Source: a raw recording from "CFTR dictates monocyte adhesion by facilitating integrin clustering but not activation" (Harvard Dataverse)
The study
The authors ask how CFTR, the channel mutated in cystic fibrosis, affects monocyte adhesion and the integrins that mediate it. In the flow assay they compare monocytes with or without the chemokine CCL2 and with 0, 10 or 50 µM CFTR inhibitor, on three experiment days.

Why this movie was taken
It is one of many short recordings from the 'Adherence' series, experiment of 2022-09-14, field 9. 'Adherence' names the assay, not the behaviour of each cell. This is a control: no CFTR inhibitor and, inferred from the folder label, no CCL2. The paper describes a chamber coated with P-selectin and ICAM-1. The source of the monocytes, the shear stress and the time since flow began are not recorded. The image is unlabelled transmitted light with DIC-like relief, so integrins cannot be seen. Dark bands at the top or bottom appear to be channel walls. The single panel is 512 x 512 px, about 0.97 µm per pixel (inferred). All 30 raw frames are shown, 0.1 s apart (rate inferred), from 0 to 2.9 s, without registration or shading correction. Cell density differs between fields.

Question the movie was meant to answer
Without CCL2 or inhibitor, how do monocytes on this coated surface behave under flow, and which, if any, stay in place over about 3 s?

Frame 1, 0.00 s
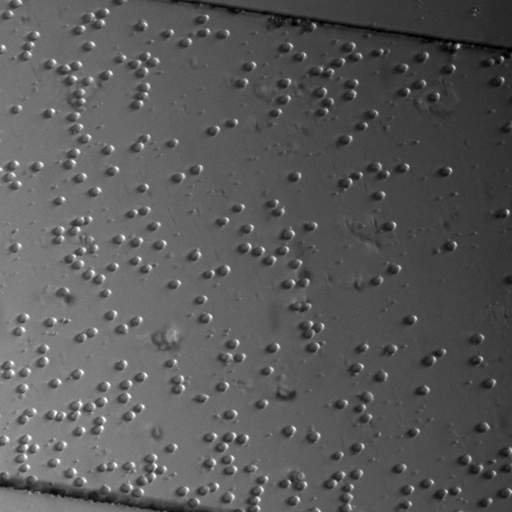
Monocytes are lying on a flow-chamber floor that stands in for inflamed vessel wall, coated, according to the paper, with P-selectin and ICAM-1. In other work, PSGL-1 on the tips of leukocyte microvilli forms fast, short-lived bonds with P-selectin, which slow the cell and let it roll. The β2 integrins LFA-1 and Mac-1 then hold ICAM-1, weakly when bent and firmly once activated. CCL2, acting through CCR2, normally helps deliver that activating signal. Here it is presumably absent and CFTR is uninhibited, so this field probes the baseline: how far selectin binding, and any integrin activity it triggers itself, can hold monocytes against flow. In neutrophils, PSGL-1 engagement alone extends β2 integrins locally within a fraction of a second (PMC9692129).

At this moment about 280 cells, each roughly 10 µm across, populate the surface between the channel walls. Nearly all are round and sharply outlined, with no obvious flattening or lamellipodia, so they have not visibly spread. Many sit in pairs or short chains, perhaps because arrested cells capture passing ones, though settling or clumping could do the same. A few blurred objects probably lie out of the focal plane, and the tiny particles may be debris or platelets. One frame cannot separate rolling, firmly held and merely settled cells; displacement over the next 3 s will help.

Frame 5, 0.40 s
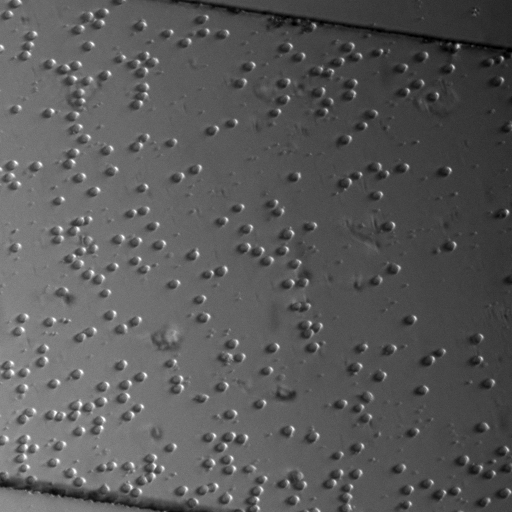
Almost the whole monocyte population is creeping downstream along the channel rather than standing still. A typical cell advances about 0.5 µm in 0.4 s (1–1.5 µm/s), and about five in six move less than 1 µm. Only a handful cover 2–2.5 µm, or 5–6 µm/s, while the fixed residue holds still. The last cell of a central chain moves about 2.4 µm while its neighbour moves about 0.5 µm, so this is not stage drift.

The faster cells match rolling on P-selectin as measured elsewhere (mouse neutrophils, about 5 µm/s at high shear; PMC4928115), where new PSGL-1 bonds form at the front as rear bonds break. Rolling is therefore the likely explanation, though cell rotation cannot be resolved and sliding on weak tethers is possible. The slow majority may be braked by more selectin bonds, or by integrins briefly holding ICAM-1. Roughly one cell in six moves less than 0.25 µm, and 0.4 s cannot tell whether those are arrested. No monocyte clearly detaches or streams past. The larger blurred objects stay fixed, so they are more likely residue than passing cells.

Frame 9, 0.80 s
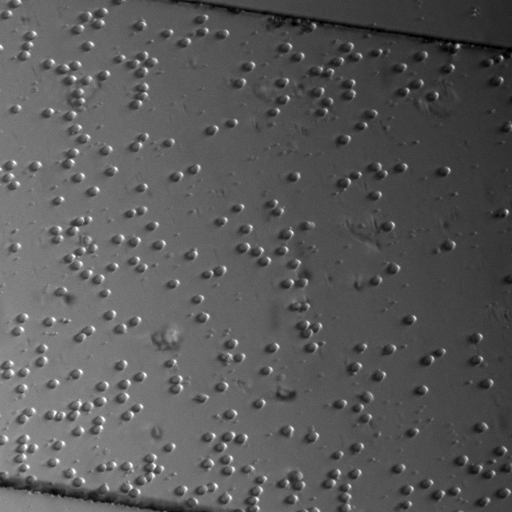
The monocytes keep creeping in the same direction at a range of speeds, as expected if each is held by a different set of bonds. The typical cell again advances about 0.5 µm in 0.4 s. A few cover 2–2.7 µm (5–7 µm/s), including the cell at the end of the central chain. One cell in the middle of the channel starts to let go: it moves about 2 µm in the last 0.1 s alone, bringing its total to 3.7 µm. The fixed residue holds still.

Neighbours experiencing similar flow can differ this much, so local adhesion probably sets the pace, perhaps through the number and lifetime of PSGL-1–P-selectin bonds, with transient integrin–ICAM-1 bonds adding a brake. The mid-channel cell's surge would fit the loss of a load-bearing bond. I see no clear release into free flow and no spreading, so the tethers hold overall, but firm arrest remains unproven.

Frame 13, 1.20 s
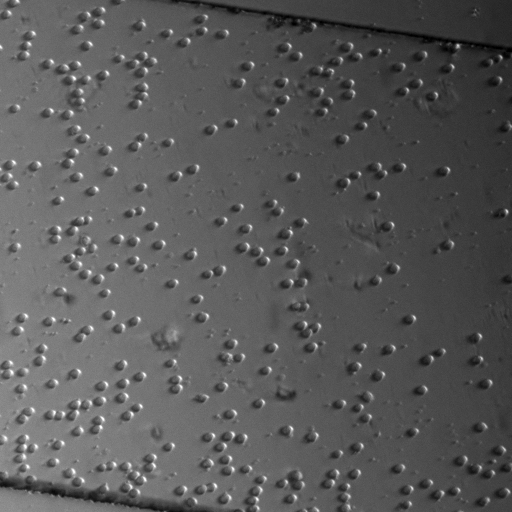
Tethering is failing and re-forming in a few monocytes, on top of the slow creep. The cell in the middle of the channel surges about 6 µm downstream, most of it by 1.0 s at a peak of 30–35 µm/s, then slows to a few micrometres per second. In a cluster near the lower wall, an inner cell slips past its downstream neighbour between 1.0 and 1.1 s, a step of about 15 µm at roughly 150 µm/s, and stops touching that neighbour by 1.2 s. Another member of the cluster, in place at 1.1 s, is only a faint smear at 1.2 s, so it is probably letting go too.

This stop-and-go motion suggests that load-bearing PSGL-1–P-selectin bonds broke before enough new ones had formed ahead, so flow carried the cell until fresh bonds caught it. In rolling neutrophils, the breaking of a single membrane tether is enough to make the cell jump forward (PMC4928115). A brief integrin–ICAM-1 bond, or simple blocking by the neighbour, could also contribute to the catch.

Most other monocytes shift less than 1 µm, and the fastest creepers reach 2–3 µm. All remain round, giving no sign of integrin-driven spreading.

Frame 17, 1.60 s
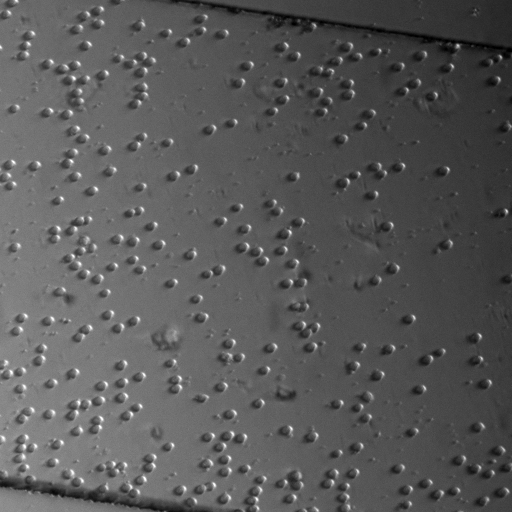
Two monocytes now probably lose their hold altogether. In a short row near the lower wall, the middle cell had crept only about 1 µm since the start, then is gone at 1.30 s, while the cells on either side barely move. A faint streak runs from just downstream toward the edge of the view in that same frame, probably the freed cell carried off by near-wall flow. The cluster member that smeared at 1.20 s also goes: a blurred body beside the next group at 1.30 s is followed at 1.40 s by a streak some 70 µm long. Streaks of that length imply several hundred µm/s, far above any creeping cell, so the resting creep depends on bonds holding against strong flow.

The cell that stepped earlier in that cluster probably steps again, about 20 µm between 1.30 and 1.50 s, and lodges against the same downstream group. Crowded neighbours may slow such a cell enough for PSGL-1 to rebind P-selectin, or may simply block it. The group's upstream cell is displaced nearly 4 µm as these cells arrive, perhaps by contact.

Most other monocytes shift less than 1 µm, and the fastest reach 2–3 µm. Weak, turning-over bonds still fit best, while those that barely move could be held by integrins or longer-lived selectin tethers. None spreads.

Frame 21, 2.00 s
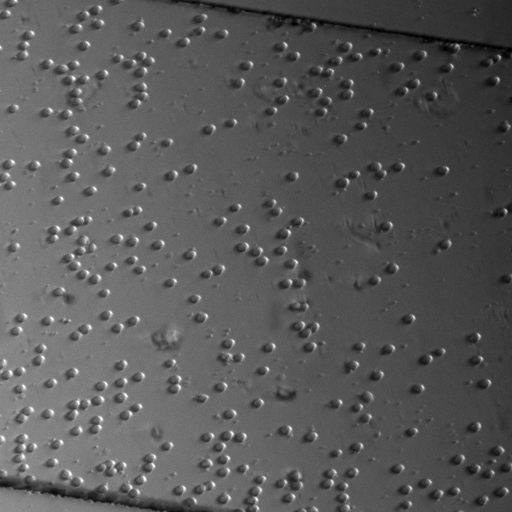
The tethering on this floor holds through the interval. Monocytes keep creeping downstream, and I see no clear detachment or long step among those I can follow. The fastest advance about 3 µm in 0.4 s (8 µm/s), most move less than 1 µm, and all remain round. The earlier losses and jumps therefore look like rare failures of individual cells, not a general loosening.

Bond turnover still seems to set the pace. In one touching pair, the downstream cell slips ahead by about 2.5 µm while its partner moves 1 µm. Most of that advance comes in the first 0.2 s, a small-scale stop-and-go that would fit PSGL-1–P-selectin bonds breaking and re-forming. Near the lower wall, the cell that had just lodged in a group does not settle: it slides about 3 µm past neighbours that move less than 1 µm, so contact slowed it without arresting it. Elsewhere, a creeping monocyte gains about 1.5 µm on a slower cell ahead. Slow cells may thus pile up behind better-held ones, which could help build the short chains without any active capture.

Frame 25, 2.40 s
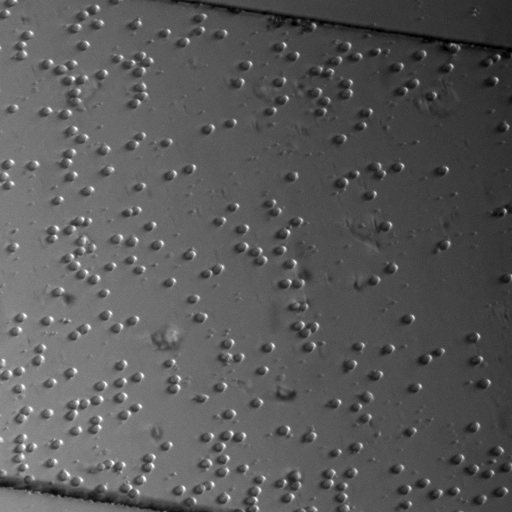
One monocyte probably loses its hold again late in this interval, against a background of otherwise intact tethering. In a tight group near the lower wall, the cell that lodged there after two earlier steps slides about 3 µm in 0.3 s, roughly 11 µm/s, faster than any other cell I can follow. It is missing at 2.40 s, while a faint smear lies about 15–20 µm downstream. If the smear is that cell blurred by its own motion, it moved at well over 100 µm/s, more like near-wall transport than rolling. The link is uncertain, and the cell could still be recaptured. A quickening creep followed by an abrupt exit suggests that only a few PSGL-1–P-selectin bonds held it, so failure of the last ones freed it at once.

Elsewhere, the fastest monocytes creep about 2.5 µm in 0.4 s (6–7 µm/s), most move less than 1 µm, and none spreads. Release thus remains rare, as expected if bonds fail by chance and, presumably, few integrins are activated without CCL2. It recurs in one weakly held cell, so cells may also differ in how well they bind.

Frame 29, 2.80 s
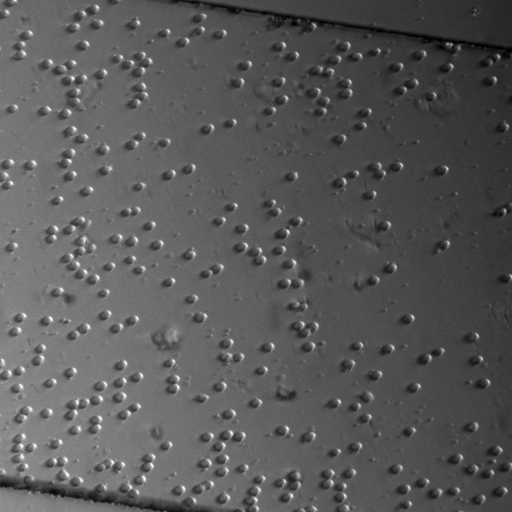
A monocyte moving fast near the floor is probably captured here: a smear near the lower wall shifts some 20–25 µm downstream by 2.50 s, and at 2.60 s a sharp, round cell sits there. It advances about 2 µm per 0.1 s until 2.70 s, down from roughly 200 µm/s to about 20 µm/s, then slows to a few µm/s against a downstream neighbour. If this is the cell that left its group, the release I suspected at 2.40 s was a long step of about 40 µm rather than a loss, the third such step by the same cell.

The cell had already slowed while a small gap still separated it from the neighbour, which favours new PSGL-1–P-selectin bonds to the floor. Contact may then have blocked it, or L-selectin–PSGL-1 bonds between cells, known from other leukocytes, could have helped. This supports capture as one route to pairs, alongside catching up.

In a separate cluster left of centre, the upstream cell of a pair, in place since the start, has slid about 2 µm across the stream around its partner and is smeared at 2.80 s, so it is probably slipping free. The rest still creep less than 3 µm, mostly under 1 µm, unspread, so selectin bonds plus little integrin activation remains plausible.

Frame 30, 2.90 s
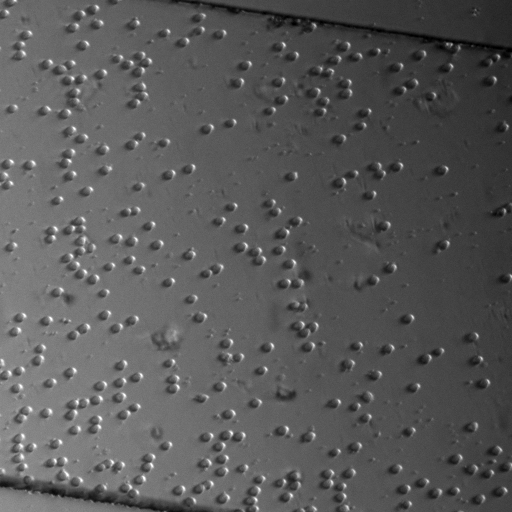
The upstream cell of a pair, left of centre, completes its slip and is caught again within the same cluster. It had stayed behind its partner since the start. Between 2.70 and 2.90 s it swings around the partner, about 6 µm downstream and 6 µm across the stream, most of that in the last 0.1 s (roughly 70–80 µm/s). At 2.90 s it is sharp and round again, tucked between the partner and another member. It is therefore a resident cell changing its hold, not a passing one being captured.

Its bonds to the floor probably failed while the partner blocked the direct path, so flow carried it around the side. The next cluster member then probably stopped it, perhaps long enough for PSGL-1 to bind P-selectin again. Direct cell–cell bonds could also help, and one frame cannot show whether the hold lasts.

Elsewhere, cells move about 1 µm or less in 0.1 s and none visibly spreads. Over 2.9 s, then, nearly all monocytes are retained but creep slowly, with occasional steps, losses and captures. Transient selectin bonds explain this well, but the few stationary cells could also be integrin-held, and this movie cannot tell which.

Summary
Nearly all monocytes on this P-selectin/ICAM-1 floor stay attached for 2.9 s while creeping in one direction along the channel. Of about 240 cells followed throughout, two thirds advance 2–6 µm in total and a quarter more than 6 µm. The median is 4.7 µm (1.6 µm/s), and the fastest creepers reach 5–8 µm/s at times. Fixed residue and a few cells stay put, so this is not stage drift. The likely mechanism, known from other work, is rolling: PSGL-1–P-selectin bonds form at the front as rear bonds break. Integrin–ICAM-1 bonds may add a brake.

Occasional cells break this pattern. One in the middle of the channel surges about 7 µm at 0.7–1.0 s. Near the lower wall, one cell probably makes three steps, of about 15 µm (1.0–1.1 s), 20 µm (1.3–1.5 s) and 40 µm (2.3–2.6 s), stopping beside other monocytes each time. Two cells there let go at 1.1–1.4 s and leave streaks downstream that imply several hundred µm/s. One pair member swings around its partner at 2.7–2.9 s. These links between frames are inferred. No monocyte visibly spreads.

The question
The movie answers this largely. In this control, nearly all monocytes are retained but creep slowly at varied speeds. Only about 5% (11 of 240) stay within 1 µm over the whole movie, including a few cells in the lower half of the channel and several within upper groups. Steps, release and recapture are rare (0.7–1.5 s and 2.3–2.9 s).

Two other control fields from the same day also creep, with 1–3% of cells within 1 µm. In two fields with CCL2, roughly 70–90% of cells stay within 1 µm, most of them within 0.1 µm. Creep is therefore not a limit of the recording, and it fits adhesion without chemokine-driven arrest, although this is a comparison of a few fields.

Remaining in place for 3 s does not prove integrin-mediated arrest, since long-lived selectin tethers, nonspecific sticking or poor cell health could look the same. Rotation is not resolved, so rolling is likely but unproven. With no inhibitor and unknown shear stress, this movie says nothing about CFTR's effect.

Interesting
First, several chains run across or obliquely to the flow, rather than along it. Held cells may disturb near-wall flow and deflect passing cells to their sides, or the cells may have settled that way. The pattern is clear, but its cause is uncertain. Longer recordings from flow onset, with and without L-selectin or PSGL-1 blockade, would test it.

Second, one cell near the lower wall probably lets go and stops three times, each time beside another monocyte. Clusters could promote capture by slowing cells or by binding them directly, while repeated release points to a cell with few working tethers. I am fairly sure of the steps, less sure that one cell made all of them, and unsure of the mechanism. Higher frame rates, PSGL-1 staining and comparison of capture rates at low and high cell density would help.

Third, creep is intermittent: one monocyte in an upper-left group moves nearly 4 µm between 0.7 and 1.0 s, then returns to an ordinary 1–2 µm/s. In rolling neutrophils, single tether breaks cause such forward jumps (PMC4928115), so one load-bearing tether may have failed here. The surge is clear, its cause is not. Faster imaging with a membrane label, and an ICAM-1-free coating, could show whether tethers or integrins set the pauses.

